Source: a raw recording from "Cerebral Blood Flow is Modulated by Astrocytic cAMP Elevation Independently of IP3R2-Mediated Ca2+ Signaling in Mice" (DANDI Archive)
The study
Astrocytes wrap the brain's blood vessels. The authors ask whether raising astrocyte cAMP changes vessel diameter, and whether this needs calcium release through IP3 receptor type 2. bPAC, a bacterial enzyme that makes cAMP under blue light, was expressed in mouse cortical astrocytes by AAV.

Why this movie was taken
It is one of many recordings of bPAC and control mice given a 25 ms blue-light pulse; it was not chosen for what it shows and may be uneventful. It shows a bPAC male (C57BL/6j, 10 weeks, ketamine-xylazine), somatosensory cortex from above, by one-photon macroscope. Left: a red astrocytic calcium indicator, brighter as calcium rises; vessels are dark and single cells unresolved. Right: smoothed change from the first 14 s (mid-grey none, white brighter, black dimmer; ±26.8%). Blood volume, movement and bleaching also alter brightness; none is corrected. The pulse is expected at about 14 s, but is neither stored nor clearly visible in this file. The clip is an excerpt (raw frames 255-704 of 1600), three raw frames averaged per movie frame, about 0.6 s apart, 0 to 89.4 s. Contrast is fixed; spatial scale is not recorded; orientation may be rotated or mirrored.

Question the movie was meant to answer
Does the astrocyte calcium-indicator signal change after the expected pulse in a bPAC mouse, and if so when, where and in which direction?

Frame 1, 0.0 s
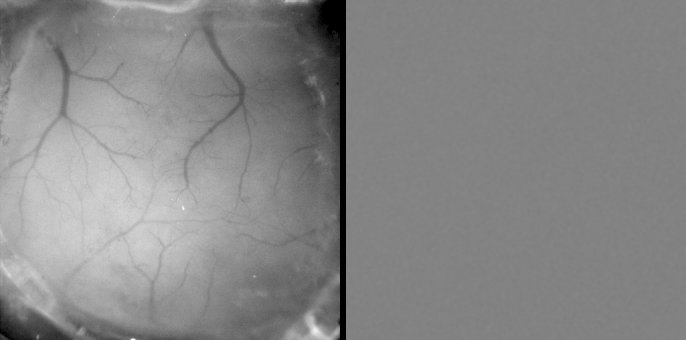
Astrocytes tile this patch of mouse somatosensory cortex, and each one sends endfeet onto the vessels running over and into the tissue. Their calcium indicator supplies the diffuse glow, which pools many unresolved cell bodies, fine processes and endfeet. The branching pial vessels stand out dark, mainly because haemoglobin absorbs light and the blood carries no indicator. Brightness differences across the window probably reflect uneven expression and illumination as much as calcium.

In astrocytes generally, Gq-coupled receptors generate IP3, which opens IP3 receptor type 2 on the endoplasmic reticulum and releases stored calcium. The experiment enters by another route: blue light should make bPAC produce cAMP directly inside astrocytes, bypassing their receptors. The test is whether that cAMP also recruits calcium and, in the wider study, alters vessel diameter.

The network is now at rest before the expected pulse. The change map is nearly uniform, with no local patch or vessel-shaped departure, so no calcium event stands out from the baseline to which this frame itself contributes. Ketamine-xylazine probably favours this quiet, since anaesthesia suppresses spontaneous astrocyte calcium signalling in other work. The map shows relative change only, so resting calcium concentration remains unknown.

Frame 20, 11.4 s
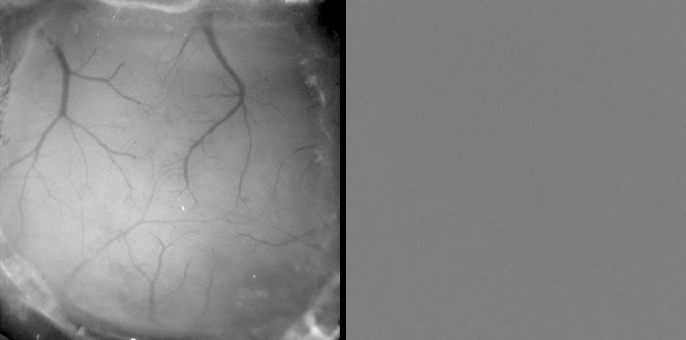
The astrocyte network stays quiet up to about 11 s, shortly before the expected pulse. No patch, travelling wave or vessel-shaped change emerges in the indicator signal, and the pial branches show no obvious change in calibre. The whole map shifts very slightly from the brighter toward the dimmer side, most of it in the first 6 s or so. A fall this small and this even probably reflects indicator bleaching, though a slow change in blood volume or in resting calcium across the tissue could look the same.

The quiet does not mean that every astrocyte is silent. In other work, much spontaneous astrocyte calcium activity is confined to fine processes, and brief, unsynchronised events of that kind would average out here. What this interval establishes is a steady population baseline, so a later departure that is larger, faster or spatially patterned would stand out from this drift.

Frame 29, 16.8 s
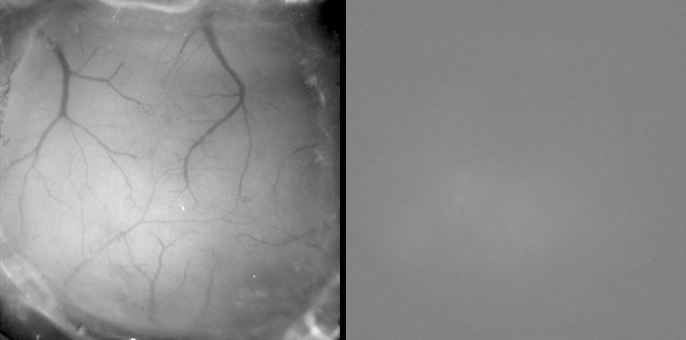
The astrocyte network leaves its baseline between 15.6 and 16.8 s, probably as many cells begin to raise cytosolic calcium together. The indicator brightens by about 4% in a broad, soft-edged patch around the fine ends of the pial branches, with faint lobes inside it, while the surrounding cortex rises by only 1-2%. This is larger and more patterned than the earlier drift, and opposite in direction.

The patch stands out from its surroundings by 16.2 s, about 2 s after the expected pulse. Such a lag would suit bPAC building up cAMP, which then recruits calcium, perhaps through Epac and phospholipase C or through PKA-sensitised IP3 receptors; neither step is visible here. Blue light can directly brighten some red indicators, but in R-GECO1 that effect decays with a half-life of under a second (PMC3586699), and two control recordings from this study show no comparable rise. Reduced blood volume could also brighten tissue, though the patch does not trace vessels and no pial branch clearly narrows. A spontaneous event remains possible. The patch may mark where bPAC expression or light was strongest.

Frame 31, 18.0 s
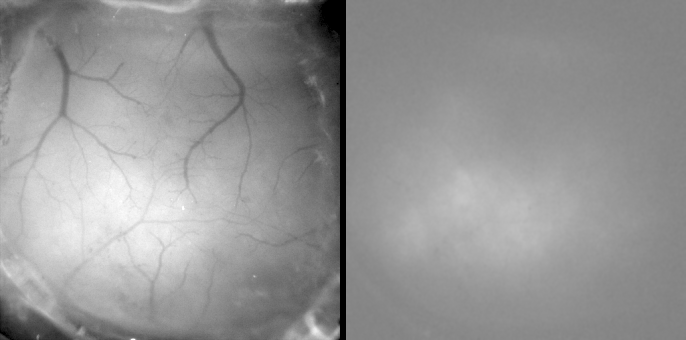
The astrocytes are now in the steep phase of the response, probably with calcium rising in many cells at once. Indicator signal in the patch climbs from about 4% above baseline at 16.8 s to about 13% at 18.0 s, and each step is larger than the one before. The same lobes strengthen in place while the soft margin broadens, and a weaker rise of about 3% appears near the far edge of the window, beside the large vessel trunks. Cells there seem to respond in parallel rather than waiting for a wavefront; astrocyte waves elsewhere usually travel only tens of micrometres per second, probably too slowly to cover this area.

An accelerating rise would suit calcium-sensitised release through IP3 receptors, or simply more cells joining; pooled signal cannot separate these. Continued growth seconds after the expected pulse weakens direct photoactivation of the indicator as the explanation. No pial branch clearly changes calibre, and the map shows no vessel-shaped pattern, so falling blood volume is an unlikely main cause.

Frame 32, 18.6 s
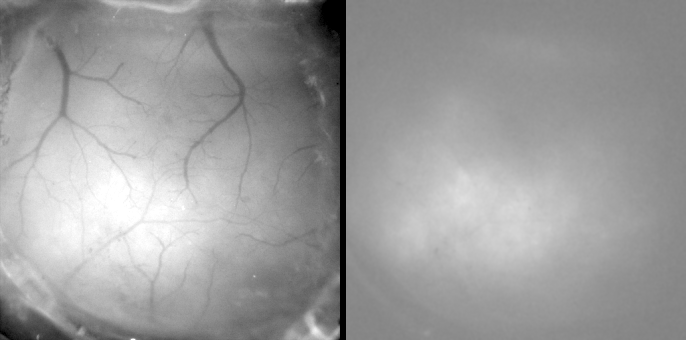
The astrocyte response is still climbing steeply, so calcium is probably still entering the cytosol faster than pumps can clear it. In about 0.6 s the patch goes from about 13% to 17-18% above baseline, a step at least as large as those just before it, with no sign of a plateau. The lobes brighten where they already were and the gaps between them fill in, while the flanking cortex and the band near the vessel trunks rise more weakly. That fits cells responding in parallel at different strengths, perhaps set by local bPAC expression or light dose.

One of the fine pial vessels now shows faintly as a line of smaller rise within the patch. Blood carrying no indicator could explain this, as could slight dilation, though no calibre change is resolved. Vessel constriction would tend to do the opposite, which further favours calcium over falling blood volume.

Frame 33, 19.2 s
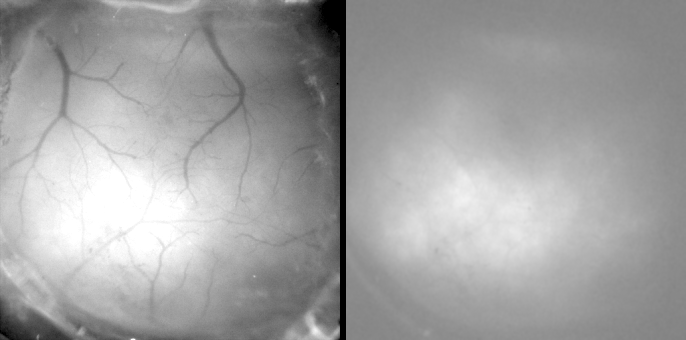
The astrocytes are still raising calcium, now about 5 s after the expected pulse, but the population has just passed its fastest rate of rise. In this 0.6 s step the strongest part of the patch gains about 4 percentage points, reaching roughly 21-22% above baseline, against about 5 points in each of the two steps before. The field as a whole also gains less than in the last step, so removal by pumps may be starting to catch up with release, or fewer cells may be joining. The lobes brighten in place, and the flanking cortex and the band beside the vessel trunks also gain, more weakly. With no front advancing outward, this still looks like parallel recruitment, although scattered light probably softens and widens the margins.

More fine vessels now stand out as thin lines of smaller rise, as expected if the signal comes from astrocytes around and beneath indicator-free blood. Slight dilation could add to these lines, but no vessel visibly changes calibre, so they are not yet evidence of a vascular response.

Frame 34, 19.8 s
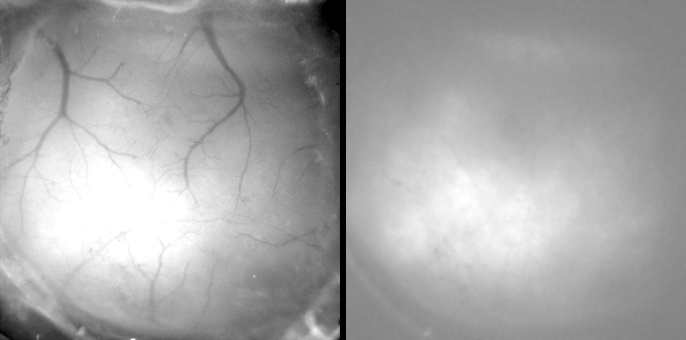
The astrocytes are still raising calcium at 19.8 s, but more slowly, and the response is growing across the whole population rather than passing from one part to another. The strongest lobes gain roughly 3 percentage points in this 0.6 s, reaching about 24-26% above baseline. That is the second smaller step in a row there, so net calcium release is probably easing in the core, while weaker cortex has slowed less. The core is now close to the map's ±26.8% limit, so a flat top there from here on need not mean a calcium plateau.

The surrounding cortex and the band beside the vessel trunks also brighten. Tissue between the two main trunks rises less than the core, at about 8-9%, yet in step with it. These regional differences persist as everything rises, which fits fixed differences in bPAC, indicator or light dose, though scattered light from the core probably contributes nearby. Fine vessels fade over the core as the signal nears the limit of the fixed display, so their loss is not evidence of constriction.

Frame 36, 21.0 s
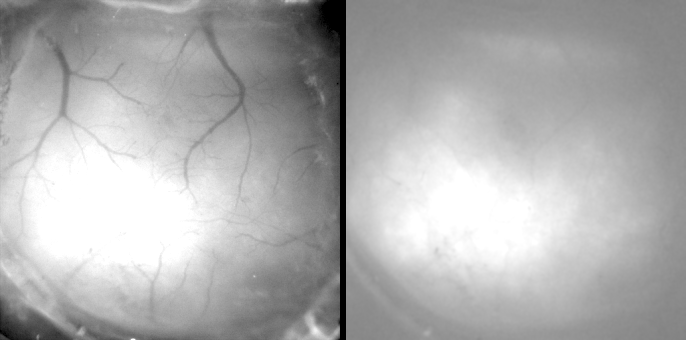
The astrocytes are still raising calcium about 7 s after the expected pulse, but the rise is now clearly slowing. Core signal passes the map's +26.8% limit by 20.4 s and the clipped area widens by 21.0 s, so its peak is hidden. The unclipped flank below the second vessel trunk still brightens, but by about 1 percentage point in the last step against about 2 at its fastest, and the whole field's gain has more than halved. Release and removal are therefore probably approaching balance. The spreading white area is mostly more tissue crossing the limit, not a calcium wave.

A 25 ms flash could drive so long a rise because bPAC outlasts its light: in neurons, currents through a cAMP-gated channel peaked about 1.2 s after a 50 ms flash began and took about 10 s to fall by half (PMC8522238). Astrocytes here are therefore probably still exposed to raised cAMP, though calcium-sensitised store release could also sustain the climb. Tissue between the main trunks still rises less than the core. Fine vessels remain as faint lines of smaller rise outside the clipped core, and no pial branch clearly changes calibre.

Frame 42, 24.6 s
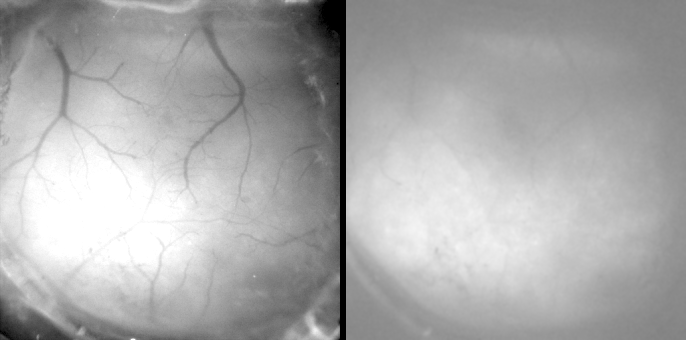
The astrocyte population passes its peak in this interval, so calcium removal probably now exceeds release. Core signal is most widely over the map's limit at about 21.6 s, 7-8 s after the expected pulse, and the field as a whole peaks near 22 s. The clipped area then shrinks, almost vanishing by 24.0 s, and the core sits roughly 20-22% above baseline at 24.6 s. Clipping still hides the true peak. The flanks peak at about 22 s and have lost only about a seventh of their rise by 24.6 s. The lobe near the window margin peaks latest, near 22.5 s, and is now as bright as the core or slightly brighter, so the strongest signal has moved there. Cells in the core may clear calcium sooner because strong release depletes stores or closes IP3 receptors, while pumps refill the stores; falling cAMP could also contribute.

Both main trunks show as faint lines of smaller rise. Vessel lines have stayed in near-constant proportion to the rise beside them, about a sixth less, and no vessel measurably widens. Blood without indicator explains this, so the lines do not suggest dilation.

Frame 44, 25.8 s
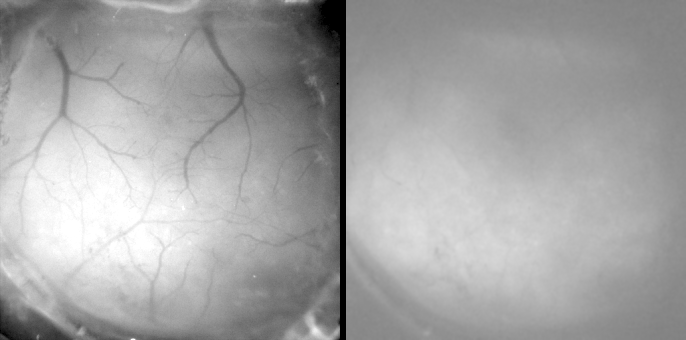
The astrocytes are now bringing calcium down across the whole responding area, with removal clearly outpacing release. The core loses roughly 2.5 percentage points per 0.6 s step, from about 22% above baseline at 24.6 s to about 17% at 25.8 s. The flanks, whose slower decline had already begun, now fall by about 1 point per step, and the lobe near the window margin also falls but is left brightest, at about 18%. The lobes dim in place with no sharp edge retreating across the tissue. Recovery is therefore widespread, though astrocytes toward the window margin lose a smaller share of their rise.

SERCA pumps refilling the stores, plus export across the plasma membrane, would explain this. The fall does not show that cAMP has dropped, because depleted stores or inhibited IP3 receptors could end release while cAMP stays high. The main-trunk lines fade in proportion to the tissue signal, as expected of blood without indicator. Diffuse blood-volume gain could still steepen the fall, but no vessel visibly changes calibre.

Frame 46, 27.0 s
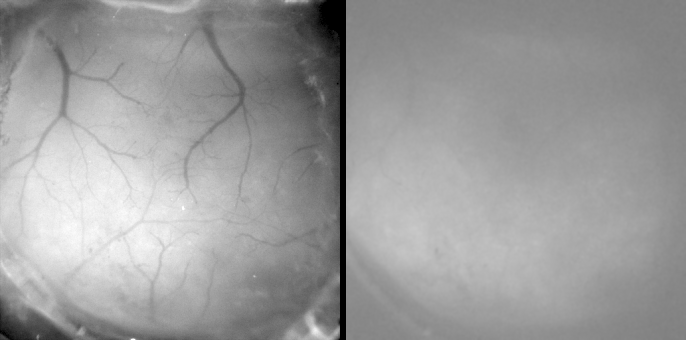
The astrocytes are still clearing calcium, and by 27.0 s, about 13 s after the expected pulse, the response averaged over the field is half its peak. The core drops from about 17% to 11-12% above baseline in two steps of about 2.5 percentage points, and the lobe near the window margin, now clearly the strongest region, drops from about 18% to 14%. Recovery has not slowed. Weaker flanks fall by fewer points, but the margin lobe has overtaken the core, so astrocytes there seem to clear calcium later or more slowly.

Pumps acting alone on a shrinking excess should remove fewer points at each step. A steady loss instead suggests that residual release is still switching off, that pumps are near saturation, or that another dimming influence such as blood volume is growing.

Red indicators release calcium within about half a second in vitro (RCaMP1h 0.41 s, R-GECO1 0.12 s half-decay; PMC3586699), so this several-second decline probably follows the cells rather than slow unbinding. bPAC activity may be fading now, although cAMP is not measured here.

The trunk lines are barely visible and no pial vessel changes calibre, so growing blood volume in these large vessels is unlikely to drive the dimming. No tissue clearly drops below baseline.

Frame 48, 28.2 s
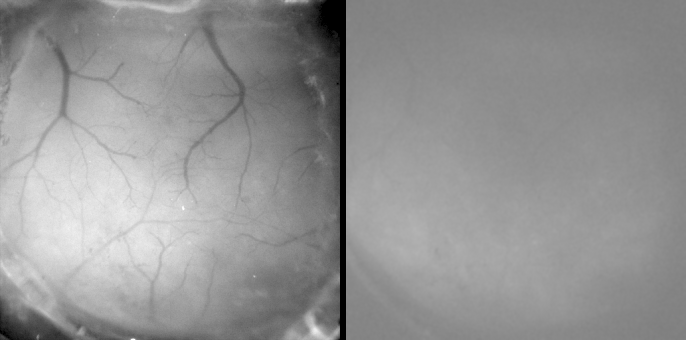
The astrocytes are still returning calcium to rest, and the recovery is perhaps beginning to slow. The core goes from about 11-12% to roughly 7% above baseline in two steps of 2.4 and 2.0 percentage points, and the lobe near the window margin from about 14% to just under 10%. A shrinking step is what pumps would produce as the calcium available to them falls, although the field as a whole slows only slightly. The original order does not survive: the margin lobe stays brightest while the core evens out with the flanks. Cells there may have stronger or longer-lasting release, or weaker removal. No tissue clearly falls below baseline.

The main trunks are still very faint lines of lower signal, weakening along with the tissue signal around them, and no vessel visibly changes calibre. The dimming remains broad rather than vessel-shaped, so calcium clearance is still its likeliest main cause, with a diffuse capillary blood-volume contribution not excluded.

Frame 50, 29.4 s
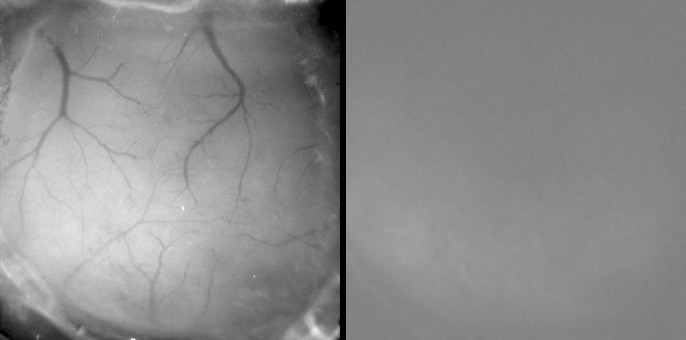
The astrocytes are continuing their calcium recovery, and it has slowed only modestly. The strongest remaining lobe falls from just under 10% to roughly 6% above baseline over two steps of about 1.7 percentage points each, and the core from about 7% to 3.5%, against 2.3-2.6 points per step in the core's steep phase. The field as a whole still loses about 1 point per step, almost as much as before. Simple pumping toward rest should taper more than this, so either residual release is still fading or something else, such as a growing diffuse blood volume, has begun to dim the tissue.

Tissue around and between the main trunks is now within about a percent of baseline, while the lobe near the window margin, beyond the first trunk's fine branches, keeps the clearest excess. Astrocytes there may have received more light or express more bPAC, or simply clear calcium more slowly.

The trunk lines are almost gone, no vessel visibly changes calibre, and no tissue clearly undershoots baseline.

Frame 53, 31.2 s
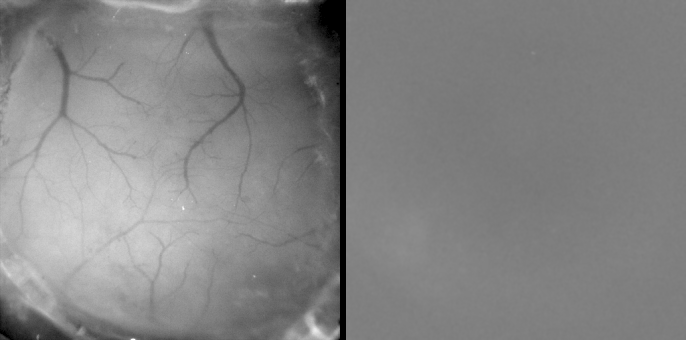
The astrocytes have now lost almost all of their calcium signal, about 17 s after the expected pulse. The lobe near the window margin loses roughly 1-1.5 percentage points per step and ends about 2% above baseline. It remains the last recognisable part of the response, while the core has reached baseline and faded into the surrounding cortex.

Tissue in the middle of the window, around and between the trunks' branches, now looks about 1% below baseline, and the core arrives at baseline still losing more than 1 point per step. Pumps alone, working on a shrinking excess, should level off as they near rest. A second influence therefore probably overlaps the end of the recovery: a diffuse rise in blood volume, calcium slipping below its resting level, or, less likely at this speed, bleaching. These cannot be separated yet. The dip is broad rather than vessel-shaped, and no pial vessel visibly changes calibre. If it deepens faster than the pre-pulse drift, bleaching alone will become a poor explanation.

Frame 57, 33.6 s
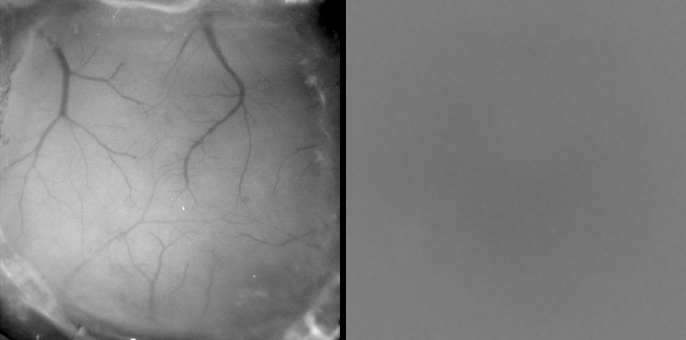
The astrocyte calcium rise is essentially over by 33.6 s, and the tissue now moves below its pre-pulse signal. The last lobe near the window margin loses its remaining excess and blends into its surroundings. The mild dip in the middle of the window deepens from about 1% to roughly 3% below baseline, gradually and without a sharp edge, while the outer cortex falls less.

This is faster and more regional than the pre-pulse drift, so bleaching alone is now a poor explanation. Astrocytes may be dropping below resting calcium, because depleted stores limit their ordinary release while pumps and export continue. Alternatively, dilation of unresolved arterioles or capillaries could add light-absorbing blood; astrocytic cAMP or calcium might drive that, but nothing here shows it. No pial vessel visibly widens and the dip follows no vessel, which argues against the large trunks but not against diffuse blood volume. Recovery back toward baseline would help separate a reversible effect from bleaching.

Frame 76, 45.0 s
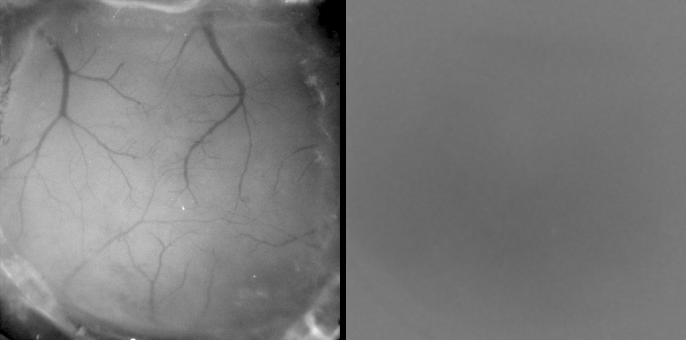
Astrocytes have settled into a shallow state below their pre-pulse indicator signal, and it has not recovered by 45 s, about 31 s after the expected pulse. The dip deepens from roughly 3% to a little over 5% below baseline, mostly by about 40 s, then changes little. It also spreads into the tissue beyond the first trunk's fine branches, where the last lobe was still finishing its decay at 33.6 s. Tissue between the main trunks, which rose less, also dips less, at about 3%.

The dip is deepest where the rise was strongest, almost a mirror image of it. That close match and the levelling off suit an after-effect better than steady bleaching. Partly emptied stores could keep resting calcium low until refilled, with export and re-entry now in balance. Sustained capillary or arteriolar dilation, adding light-absorbing blood, would look similar. No pial vessel visibly changes calibre and the dip stays diffuse, so neither is settled. Some bleaching probably contributes, especially to the smaller fall in outer cortex.

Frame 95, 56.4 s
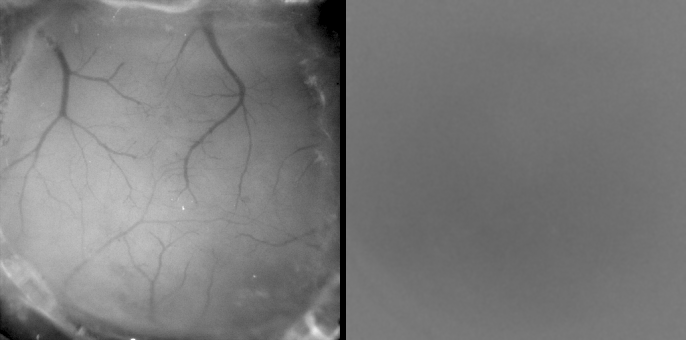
Astrocytes stay in the shallow state below their pre-pulse signal, now about 42 s after the expected pulse, and no second calcium rise appears. The dip remains about 5% below baseline where the response was strongest, easing slightly from about 5.3% to 4.9% in the last few seconds. That change is small but exceeds the frame-to-frame scatter and is larger there than at the window margins, so it may be the first sign of recovery.

This long plateau shows that steady bleaching alone does not explain the dip, because bleaching should keep lowering the signal; a slow recovery could be offsetting it. Incompletely refilled stores holding resting calcium low, or a sustained gain in diffuse blood volume, both still fit. No pial vessel visibly changes calibre. If cAMP is still raised, it is not producing another visible population-wide calcium rise, perhaps because release remains refractory, though cAMP may equally have been broken down by now.

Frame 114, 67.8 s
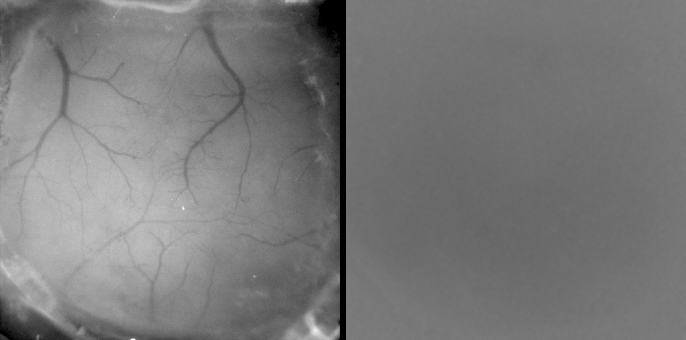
Astrocytes change little over these 11 s: where the response was strongest they stay just under 5% below their pre-pulse indicator signal, now roughly 54 s after the expected pulse. The dip keeps its position across the middle of the window and the tissue beyond the first trunk's fine branches. The shallowing suspected at 56.4 s holds and grows by a few tenths of a percentage point relative to the window margins, so a very slow partial recovery is probably under way.

The after-effect has now lasted several times longer than the calcium rise itself. If calcium is truly low, SERCA refilling alone might be expected to restore rest sooner, so lasting cAMP signalling or calcium lost from the cells may be involved; this is a guess. A sustained diffuse gain in blood volume fits as well. Permanent bleaching during the bright phase could add to the dip but could not account for a recovering part. No pial vessel visibly changes calibre, and no second population-wide calcium rise appears.

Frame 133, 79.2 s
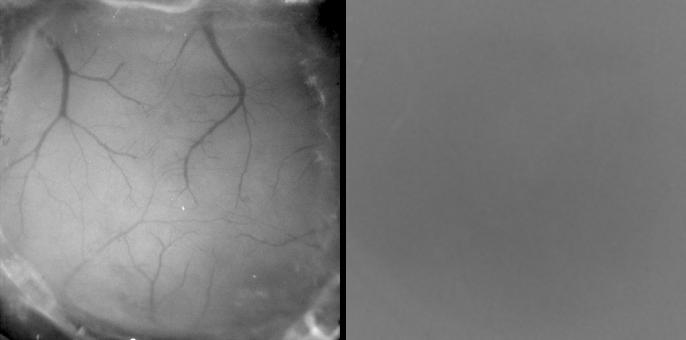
Astrocytes remain in the shallow after-effect, about 4.5% below their pre-pulse indicator signal where the response was strongest, and now roughly 65 s after the expected pulse. No second population-wide calcium rise appears. The dip continues to ease by a few tenths of a percentage point, more there than in the outer cortex, so whatever holds the signal down is relaxing very slowly.

The first trunk shows as a faint line, less than 0.5% less dim than its surroundings, around its fork and along the branch leading toward the window margin, clearest from about 75 s. Measured along the vessel, this line has been growing slowly since the dip began rather than appearing suddenly. Part of it is expected, because indicator-free blood shows less of any change in the tissue around it, whether up or down. The branch's line grows somewhat more than that, so slightly less blood there, as from mild constriction, or a small focus change remains possible; sideways movement of the vessels is negligible. No change in the vessel's calibre is visible. The line also gives no support to dilation of this trunk as the cause of the broader dip, although diffuse capillary blood volume remains possible.

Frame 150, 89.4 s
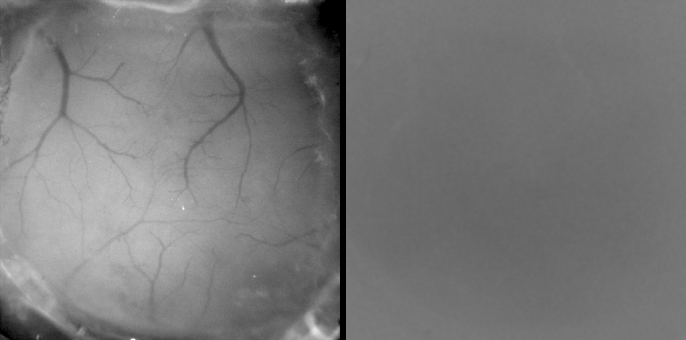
Astrocytes end the clip still about 4.5-5% below their pre-pulse indicator signal where the response was strongest, roughly 75 s after the expected pulse, with at most a small partial recovery and no second population-wide calcium rise. The last few seconds dim by about half a percent in every cortical region and less at the margins, so they probably reflect a general fluctuation.

The vessel lines persist. The first trunk's stem line weakens near 84 s and returns, and by 89.4 s similar faint lines follow parts of the second trunk. Most of this is expected over indicator-free blood when the tissue dims. The first trunk's branch gains most, and its apparent width falls by only 2-3%, close to the measuring scatter, so constriction stays unproven. A control recording also develops fainter vessel lines, so they need not depend on bPAC.

Overall, this bPAC mouse shows one broad brightening that starts about 2 s after the expected pulse, peaks near 7-8 s and is gone by about 20 s. Its strength and parallel time course fit an astrocyte calcium rise, probably cAMP-driven. Two control recordings lack it and three other bPAC recordings show it, which supports the link, but none of them tests IP3 receptor type 2. The lasting dip could be low calcium or diffuse blood volume, with some bleaching.

